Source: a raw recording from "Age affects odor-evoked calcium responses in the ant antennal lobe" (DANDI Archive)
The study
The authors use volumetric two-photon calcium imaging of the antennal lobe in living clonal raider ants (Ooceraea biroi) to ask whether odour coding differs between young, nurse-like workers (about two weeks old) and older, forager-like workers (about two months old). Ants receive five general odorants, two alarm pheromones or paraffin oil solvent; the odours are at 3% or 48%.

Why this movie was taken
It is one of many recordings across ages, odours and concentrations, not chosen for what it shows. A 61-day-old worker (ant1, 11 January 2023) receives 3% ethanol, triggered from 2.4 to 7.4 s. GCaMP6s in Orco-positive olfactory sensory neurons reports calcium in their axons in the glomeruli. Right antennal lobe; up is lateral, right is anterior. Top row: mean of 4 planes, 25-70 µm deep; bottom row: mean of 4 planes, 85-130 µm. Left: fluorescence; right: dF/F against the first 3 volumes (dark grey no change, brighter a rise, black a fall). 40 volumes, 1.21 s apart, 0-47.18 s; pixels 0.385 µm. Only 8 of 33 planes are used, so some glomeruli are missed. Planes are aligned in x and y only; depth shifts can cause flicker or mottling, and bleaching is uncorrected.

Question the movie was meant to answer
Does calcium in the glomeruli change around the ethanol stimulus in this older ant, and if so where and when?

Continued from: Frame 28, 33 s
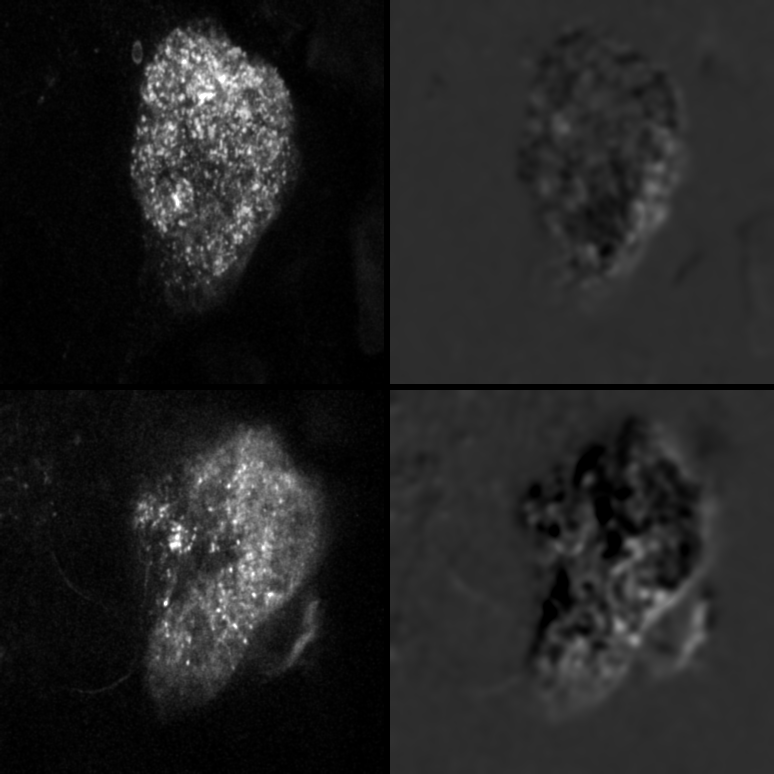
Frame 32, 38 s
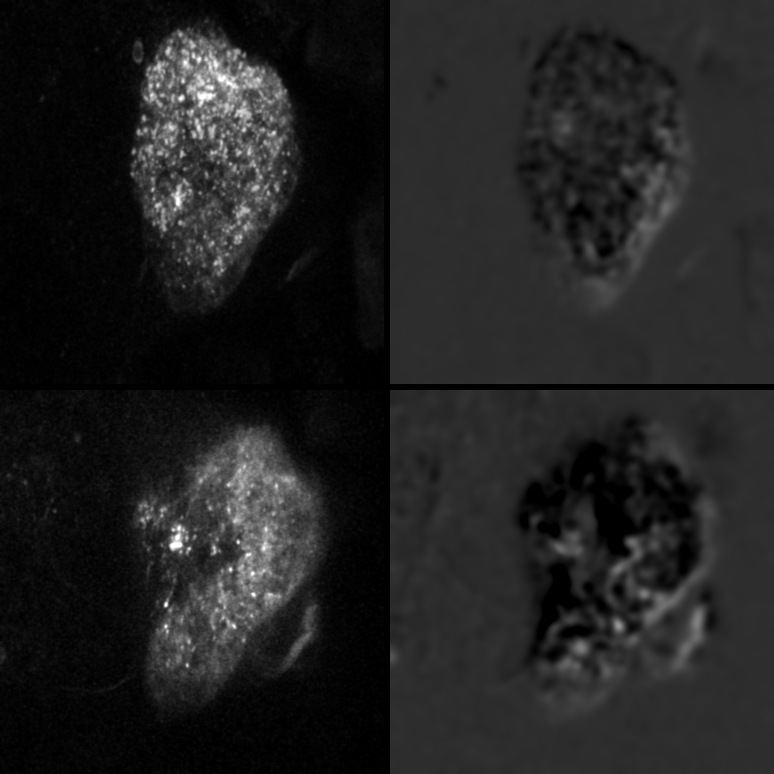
The superficial lobe stays fairly close to its baseline depth about 27 to 30 s after ethanol ended, drifting only modestly from 36 s, while the deep lobe is displaced more, and the sensory axons show no new glomerular response. The deep dF/F falls are shallowest at 35 s, then spread around the core and along the posterior margin by 38 s. Superficially, falls reappear mainly in the medial half and stay much weaker than at 30 s, while the anteromedial rim and medial tip brighten. Meanwhile the posteromedial ring of terminals collapses into a narrower cluster. This coupling to anatomy again argues against silenced axons, and bleaching should not ease and return. The different size of the changes at the two levels again suggests uneven deformation.

The anteromedial rod is dim at depth at 35 s without a clear superficial counterpart, but visible at both levels at 38 s, so it is not a simple depth gauge.

The rise over the bright posterior terminals of the deep core changes from arc to patch, still favouring shifted terminals over local calcium.

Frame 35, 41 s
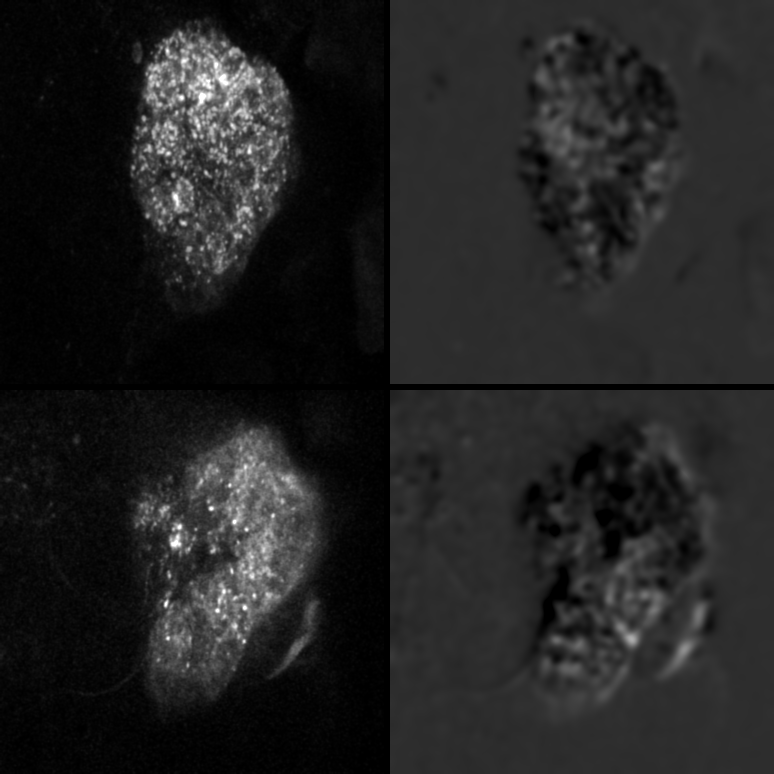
About 32 to 34 s after ethanol ended, the lobe is probably shifting to another level rather than simply returning, and the sensory axons show no convincing new response. The deep dF/F falls shrink at 40 s, most clearly along the posterior margin, as the anteromedial rod becomes a dim, bent profile. At 41 s the rod is long and sharp again, and many bright terminals come into view across the medial half.

Those terminals carry a rounded, mottled dF/F rise in the deep anteromedial lobe, building from 40 s. Its outline could suggest a glomerulus, but its dark gaps, its coupling to the redrawn anatomy and the long delay favour displaced terminals over calcium entry.

The superficial falls also ease at 40 s, then become coarse mottling at 41 s as the posteromedial ring partly reopens and the anteromedial rim and medial tip dim. The rise over the bright posterior terminals has largely gone, further weakening the case for sustained input there.

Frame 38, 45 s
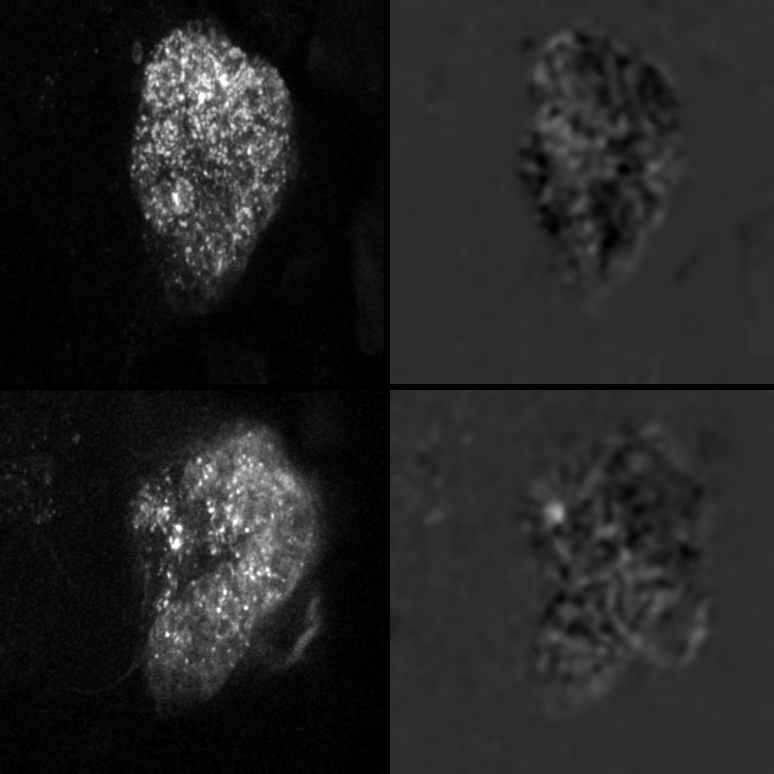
The deep lobe is probably moving back close to its baseline depth, about 35 to 37 s after ethanol ended. Its dF/F falls shrink in steps and are mostly weak mottling by 45 s, while a rounded anterolateral outline studded with terminals, like the one at 1 s, is visible again. The rounded anteromedial rise breaks up as the rod shortens, supporting displacement there. The superficial lobe follows a different course: its falls soften at 42 and 44 s, then coarsen at 45 s, so the tissue is still deforming unevenly.

One compact rise goes against this trend. It appears at 42 s in the posterior terminal cluster, beside the brightest puncta, and strengthens through 45 s while its surroundings flatten. Local calcium entry is therefore more plausible than I allowed at 41 s, though shifted bright terminals could still produce it. It looks smaller than a whole glomerulus, and starting so late, it would more likely be spontaneous activity than a response to ethanol.

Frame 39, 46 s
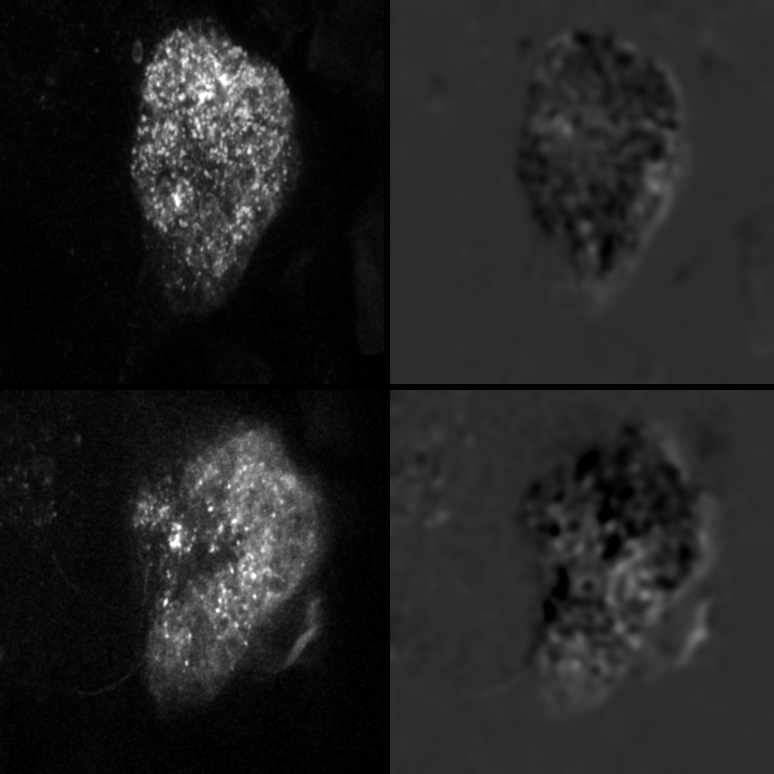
The deep lobe has probably been displaced again about 39 s after ethanol ended, so its approach to baseline depth was brief and the sensory axons still show no convincing response. Within one volume, bright terminals disappear from the lateral part, the studded anterolateral outline smooths out, and dF/F falls spread through the lateral half and along the posterior margin. A mottled, rounded anteromedial rise returns, much as at 41 s, with a thin rise along the anterior edge. The superficial lobe also brightens along its anteromedial rim, so both levels move, but the rod stays sharp, again suggesting uneven deformation.

The compact rise in the posterior terminal cluster vanishes in this same step. GCaMP6s usually fades more gradually after strong input, so I was too generous to local calcium at 45 s: displaced terminals now fit better. Real activity could still have been carried out of the sampled planes.

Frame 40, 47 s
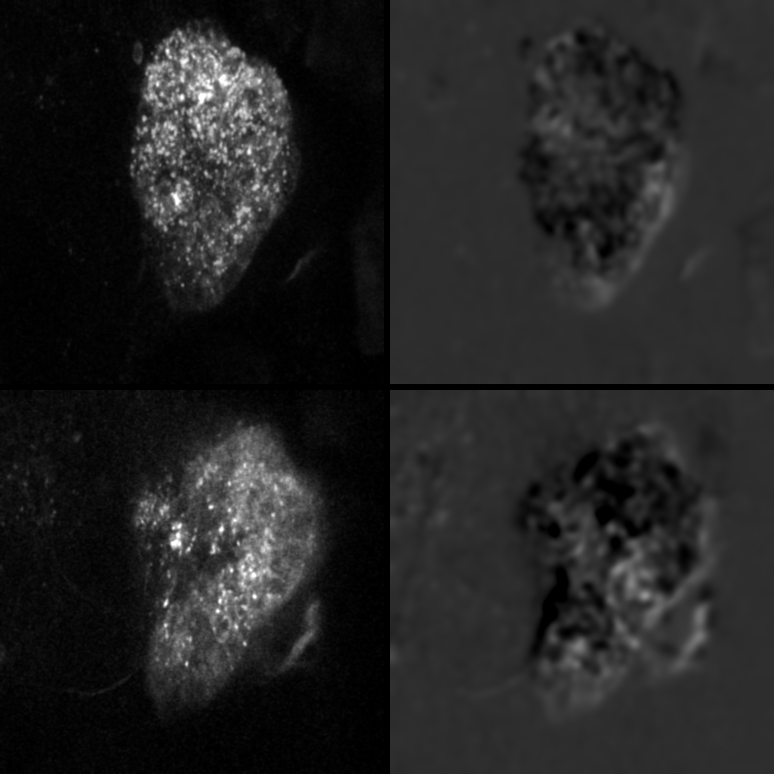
The lobe is probably still moving in the direction it took at 46 s, and the recording ends about 40 s after ethanol without a convincing glomerular response. The anteromedial rod now also appears in the superficial planes while staying visible at depth, as at 38 s, and the superficial anteromedial rim and medial tip brighten with it. Deeper, separate dF/F falls merge into a band along the posterior margin of the medial half, and a small ring of terminals becomes clearer medially. Local silencing of axons would not bring the rod into new planes.

The rounded anteromedial rise strengthens slightly but remains mottled, beside a brightening anterior edge, so displaced terminals still fit best. The compact deep posterior rise does not return.

Across the movie, no rise began with the odour and filled one glomerulus. The exception to the lack of odour timing lies outside the lobe: the labelled arbor posterior to it roughly doubled in brightness within about a second of the trigger and returned to rest by about 21 s. This older ant's sensory axons may have responded weakly within the lobe, or in unsampled glomeruli, but motion during the stimulus prevents calling ethanol ineffective.

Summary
Orco-positive sensory neurons carry antennal odour signals as spikes to their axon terminals, where calcium enters and drives release onto projection neurons and local interneurons. GCaMP6s reports this presynaptic input. At rest, the terminals formed dense puncta superficially and, deeper, smoother neuropil with scattered bright puncta around a dim core. Two things happened at 4-5 s, during the trigger (2.4-7.4 s). The lobe, already unsteady before ethanol, moved strongly, probably in depth: terminals were redrawn and dF/F rises and falls spread together, which displacement explains better than calcium entry or silencing. At the same time a beaded, branched arbor posterior to the lobe roughly doubled in brightness, stayed bright to about 8 s, lost half of the rise by about 12 s and was back at rest by about 21 s, while the lobe was still displaced. That smooth course, at both depths, is probably mostly calcium. From 15 to 23 s the anteromedial structure alternated between loop and rod. The superficial lobe came close to its baseline state at 33 s and stayed fairly close; the deep lobe came closest at 45 s and was then displaced again. This reversibility argues against lasting silencing or bleaching as the main cause, and the different timing suggests that the tissue deformed rather than moving as one block.

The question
Within the glomeruli, the movie answers this only partly. I saw no rise that began with ethanol and filled one glomerulus. A compact superficial posterior patch rose about 20% at 5 s and then stayed 10% or more above baseline to the end; its lack of decay, and its absence in a second ethanol trial of this ant, argue against a simple response. The deep rise beside the core followed no clear ethanol onset and changed with tissue shifts. The anteromedial rise at 47 s is far too late. A strong, lasting response across the sampled glomeruli is unlikely: a young ant given 48% isopropanol, shown the same way, brightens across the whole deep lobe. A weak or brief one could be hidden by motion or lie in unsampled planes. Outside the lobe, calcium probably did rise with the odour, in the posterior arbor from 4 s. In the second ethanol trial it rose in the same volume with the lobe nearly still. One ant says nothing about age.

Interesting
1. The posterior arbor may report an odour-linked signal outside the glomeruli. With ethylpyrazine the same ant's arbor rose less and later, at about 8-10 s, so the signal may reflect arousal or movement rather than ethanol itself. Its cell type is unknown. In larvae of this line, labelled mouthpart neurons run through the subesophageal ganglion to the brain, and a few labelled neurons lack detectable Orco (PMC13692247), so neither stray sensory axons nor other neurons can be excluded. Autofluorescent tracheae would not be expected to brighten and fade this way. Solvent trials, video of the ant and co-staining for GCaMP and Orco would test this.

2. The lobe seems to deform repeatedly, with the loop at 21 s and the rod at 38 and 47 s. Haemolymph pumping or muscle activity could drive this, and ethanol might have triggered some. I am fairly confident of motion, not of its cause. Faster imaging with video of the antennae and mouthparts would test it.

3. The terminals beside the deep core stay very bright, with compact rises at 21 s there and at 42-45 s nearby. Shifted terminals remain likelier here, but in the ethylpyrazine trial the core cluster nearly doubled from about 11 s and stayed bright for over 30 s, so slow local calcium deserves a test. A calcium-insensitive red marker and silencing the antenna would separate activity from motion and high GCaMP content.

